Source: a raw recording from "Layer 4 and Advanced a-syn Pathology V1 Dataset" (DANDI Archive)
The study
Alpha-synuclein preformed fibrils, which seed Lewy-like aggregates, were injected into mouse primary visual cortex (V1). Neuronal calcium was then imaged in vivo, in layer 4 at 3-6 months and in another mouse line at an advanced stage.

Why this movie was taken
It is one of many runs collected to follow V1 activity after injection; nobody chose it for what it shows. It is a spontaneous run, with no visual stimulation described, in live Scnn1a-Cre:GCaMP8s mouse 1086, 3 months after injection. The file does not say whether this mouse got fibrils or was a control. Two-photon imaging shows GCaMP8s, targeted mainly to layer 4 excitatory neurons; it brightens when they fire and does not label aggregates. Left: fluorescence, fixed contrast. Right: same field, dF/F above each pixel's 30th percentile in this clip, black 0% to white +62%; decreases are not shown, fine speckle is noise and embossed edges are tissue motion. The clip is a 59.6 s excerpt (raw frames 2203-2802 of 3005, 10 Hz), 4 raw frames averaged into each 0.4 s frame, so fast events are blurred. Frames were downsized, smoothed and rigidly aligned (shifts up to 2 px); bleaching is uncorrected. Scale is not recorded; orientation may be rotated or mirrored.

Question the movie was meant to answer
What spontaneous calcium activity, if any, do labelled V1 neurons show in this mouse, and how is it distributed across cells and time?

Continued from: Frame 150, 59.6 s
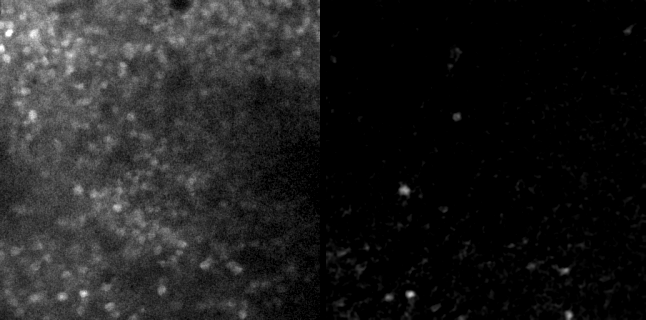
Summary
Layer 4 excitatory neurons fire on thalamic input and local recurrent excitation; each spike admits calcium, which GCaMP8s reports. Without described stimulation, these neurons fired in separate bouts, from under a second to about 10 s. At 0.0 s roughly a dozen scattered somata were active, and over the next 25 s the active set kept changing, with some cells returning. An upper-left group rose together at 26.4-28.0 s, then separated. From 32 to 42 s a looser set of upper and central cells had long, overlapping bouts, probably from repeated spiking; activity was densest at 33-36 s, with about 15 to 20 cells clearly raised against a more usual 4 to 10. The upper-left group returned at 42.8-43.6 s, and a brief upper-right cluster appeared at 50.4 s. By 59.6 s only a handful of cells were clearly raised.

A diffuse, field-wide signal repeatedly rose and fell by up to about 15%, often within 0.4 s, while many somata kept their own time course. Quiet somata brightened with it almost in proportion, and sideways movement did not predict it, so illumination or detection changes probably contribute alongside neuropil activity or small depth changes.

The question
The movie answers this partly. Labelled V1 neurons clearly show spontaneous calcium activity: it is sparse, scattered across the field and asynchronous in most cells. The frames at 0.0, 19.6 and 28.0 s show largely different active sets, with some neurons recurring. Regional grouping appears at 26.4-28.0, 42.8-43.6 and 50.4 s. The soma signals at 28.0 and 59.6 s persist when the diffuse signal is nearly absent, so they are not simply that shared signal.

The movie does not settle whether population-wide events occur. Neuropil in mouse V1 can fluctuate coherently over at least 200 µm (PMC5519560), but similar fast steps appear in other runs, including in other mice, and an optical cause is not excluded. Uncorrected bleaching may also lower late dF/F. Spike rates and any fibril effect cannot be read from it.

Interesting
1. Some neurons are active repeatedly: one lower-left and one lower-centre cell at 0.0 and 19.6 s with silence between, and an upper-left cell at 23-28 s and again at 31-43 s. Activity may be concentrated in a favoured subset. Recurrence is fairly certain; a stable subset is not. Rank cells by event rate across the full run and later sessions.

2. The upper-left group became active together twice, about 16 s apart, with many of the same cells. Shared thalamic input or local excitation could explain this; confidence is moderate, since focus shifts could reveal neighbours together. Test with motion-corrected, neuropil-subtracted traces against time-shuffled data, alongside an activity-independent label.

3. Lower-left neighbours sometimes handed over, at 48.8-51.2 s, and sometimes fired together, with two rising within the same 0.4 s at 57.2 s. Over the last 14 s their correlation is no different from chance, so neither local competition nor a fixed pairing is supported. Cross-correlate many neighbouring pairs, then stimulate single cells optically while imaging the others. Running and pupil records would show whether behavioural state shapes any of these patterns.

